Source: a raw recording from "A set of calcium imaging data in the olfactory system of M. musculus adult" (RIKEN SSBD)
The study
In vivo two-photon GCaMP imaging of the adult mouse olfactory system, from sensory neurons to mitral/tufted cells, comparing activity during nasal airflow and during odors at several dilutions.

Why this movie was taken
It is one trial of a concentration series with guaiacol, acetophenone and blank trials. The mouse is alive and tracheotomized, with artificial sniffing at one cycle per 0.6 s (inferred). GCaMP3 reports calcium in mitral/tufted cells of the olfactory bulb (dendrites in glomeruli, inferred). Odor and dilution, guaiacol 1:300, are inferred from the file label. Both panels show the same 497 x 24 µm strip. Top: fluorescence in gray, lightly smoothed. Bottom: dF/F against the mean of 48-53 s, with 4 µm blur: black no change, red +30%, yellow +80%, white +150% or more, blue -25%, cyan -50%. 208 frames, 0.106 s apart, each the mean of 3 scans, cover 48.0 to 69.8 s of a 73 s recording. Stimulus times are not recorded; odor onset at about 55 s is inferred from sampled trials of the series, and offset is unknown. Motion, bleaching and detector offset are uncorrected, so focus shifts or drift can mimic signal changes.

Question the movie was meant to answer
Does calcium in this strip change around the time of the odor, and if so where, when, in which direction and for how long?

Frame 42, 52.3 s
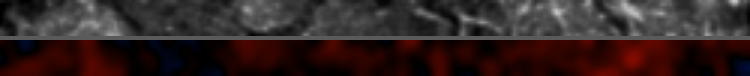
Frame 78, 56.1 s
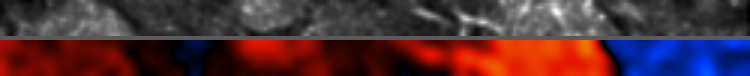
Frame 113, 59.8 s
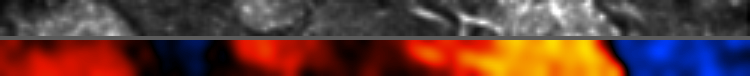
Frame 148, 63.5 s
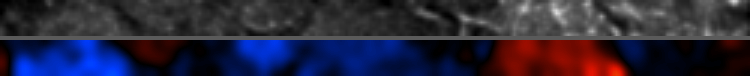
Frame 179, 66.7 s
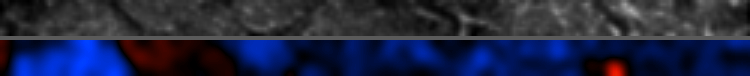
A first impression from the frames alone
Suppression from the first odor sniff, opposite to the blank, with rapid release. Seen: the far end sinks on the same sniff that first excites its neighbour. It stays 10-18% low with about a third of its sniff swing, then mostly recovers between 61.5 and 61.8 s while the neighbour is still about 40% high. My notes record up to 17% elevation of this neuropil in a blank over the same interval, so the effect relative to the stimulus switch may be larger than the dF/F suggests. Established: short-axon cells connect different glomeruli [PMC6565375]. Inference: inhibition removes airflow-driven calcium but does not simply follow this one neighbour. Odorant antagonism at the sensory neurons' receptor is another possible explanation and would also end with the odor.

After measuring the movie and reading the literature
Odor dampens sniff-linked signals in one bulb area
In one patch of one mouse's smell centre that pulses with each sniff of air, calcium fell from the first odor sniff in all four odor trials opened but rose in the single no-odor trial; exciting a bright neighbouring spot is not needed for the fall, and its cause is untested.

What these movies cannot show comes first: whether the lost signal is sensory input or is inhibited in the bulb, and whether it repeats at one dilution. Each condition is one trial in one mouse, with one blank and no calcium-insensitive channel.

Air alone makes most of this strip pulse with each 0.6 s artificial sniff. At the right end, guaiacol 1:300 damps that pulsing. On the first odor sniff the peak is -5.6% instead of +7.3%, while the adjoining tuft reaches +25%. The region then sits 13-16% below baseline with a third of its usual sniff amplitude, and is back at baseline by 61.8 s with the tuft near +37%.

The fall recurs in 4 of 4 odor trials. Epoch means are -9%, -15% and -17% for guaiacol 1:2700, 1:300 and 1:100, and -19% for acetophenone. The one blank rises 5.6%, with peaks near +18% that fade. It is not a motion or processing effect: shifts are at most 0.05 pixel, and odd and even frames, both halves of the strip, three reference windows and the separate gray panel agree in sign.

Several measurements narrow the first reader's claim. The blank rises only from its second sniff. The first-sniff deficit is about -0.13 in all four odors, so only the later level is graded. At 1:2700 and in acetophenone the tuft, left and round regions lose first-sniff signal too, so the dip is not private to the far end. The blank is itself a stimulus: left and round fall 13% and 10%. Release is slow in acetophenone.

The bright neighbour is not required: in 2 of 4 odor trials it is below its usual peak when the far end fails, and at 1:100 it adapts threefold while suppression holds. Far-end level ranks inversely with a more distant mid region in five trials, and at 1:2700 that region is slightly raised on the first sniff; at 1:300 it is not.

I lean narrowly to loss of excitatory input (about 42%) over pooled inhibition (about 40%). PMC8059884 finds suppressed calcium often with reduced glutamate; PMC8578712 finds it survives GABA-B blockade but not APV+NBQX. That the lost signal is mechanosensory is inference.

Nearest known is PMC11908152, which describes graded suppressed glomeruli. What remains is a new case: loss within one odor sniff, not needing tuft excitation, beside a blank that rises. The likely source paper could not be read; its Figure 6 or S6 may plot these trials.

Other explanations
1. Pooled interglomerular inhibition, about 40%. For: far-end level ranks inversely with the mid region (columns 103-128, about 230 um away) in 5 of 5 trials including the blank (Spearman -1, n=5; Pearson -0.86), per-sniff r -0.72 to -0.97; at 1:2700 mid is already raised on the first sniff (+0.046, 3.5 sd); in acetophenone both outlast the odor; tuft, left and round also dip first at 1:2700 and in acetophenone. PMC8578712: suppression lost with APV+NBQX, compatible with a circuit cause. Against mid as sole source: not raised on the first 1:300 sniff (+0.008, 0.5 sd), and the far-end first-sniff deficit is the same (-0.13 to -0.14) whether mid rises by 0.01 or 0.48. Shared timing alone gives such correlations.
2. Flow, valve or carrier change at switching, about 9%. For: the blank itself changes left -13%, round -10%, far +5.6%, and first-sniff dips at 1:2700 and in acetophenone are multi-regional. Against: the blank's first far-end sniff is unchanged (-0.016) while all 4 odors give about -0.13, and later signs are opposite.
3. The adjoining tuft alone, about 3%: against it 1:2700, acetophenone and 1:100.
4. Motion, focus, bleaching, detector or processing, about 4%: see checks.
5. Antagonism of background odor rather than airflow drive: included in input loss and indistinguishable here.
Remainder (about 2%): other.

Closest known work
Nearest: PMC11908152 (opened): two-photon M/T glomeruli in awake mice over odor concentrations; 125 purely falling ('D') cases, others falling then rising, suppression correlated with excitation in the field. Same: graded suppression of glomeruli. Left as new: loss of sniff-linked calcium within the first odor sniff under artificial sniffing, not requiring tuft excitation, beside a blank that rises. This is counted in one region of one mouse.
PMC8059884 (opened): suppressed M/T calcium often with reduced glutamate, read as reduced drive.
PMC8578712 (opened): suppression persists after GABA-B blockade, eliminated with APV+NBQX.
PMC6597857 (opened): artificial inhalation at 0.25 Hz; suppression rare, also seen with clean air; cites Economo 2016 for more at 2 Hz.
PMC7335155 (opened): receptor antagonism; inhibitory responses more easily detected in glomeruli than somata.
PMC13116878 (opened): basal glomerular activity partly airflow-driven, allowing graded decreases.
PMC6565375 (opened): in slices, nerve input to one glomerulus engages an interglomerular circuit that inhibits output neurons elsewhere.
Inagaki 2020 and Economo 2016: cited there, not opened.

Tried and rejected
Tuft as sole driver: rejected. Mid region as sole driver: weakened, not excluded. A first-sniff loss unique to the far end: rejected, other regions share it at 1:2700 and in acetophenone. First-sniff opposition in the blank: rejected, its rise starts one sniff later. Dose-grading of the first sniff: rejected, about -0.13 in all four. Motion or focus and processing: rejected. After-effect at 65-67 s: rejected, same in the blank. Rapid release in general: rejected, acetophenone recovers 11% then 28%. A failed registration script was rerun. Source-paper searches returned nothing.

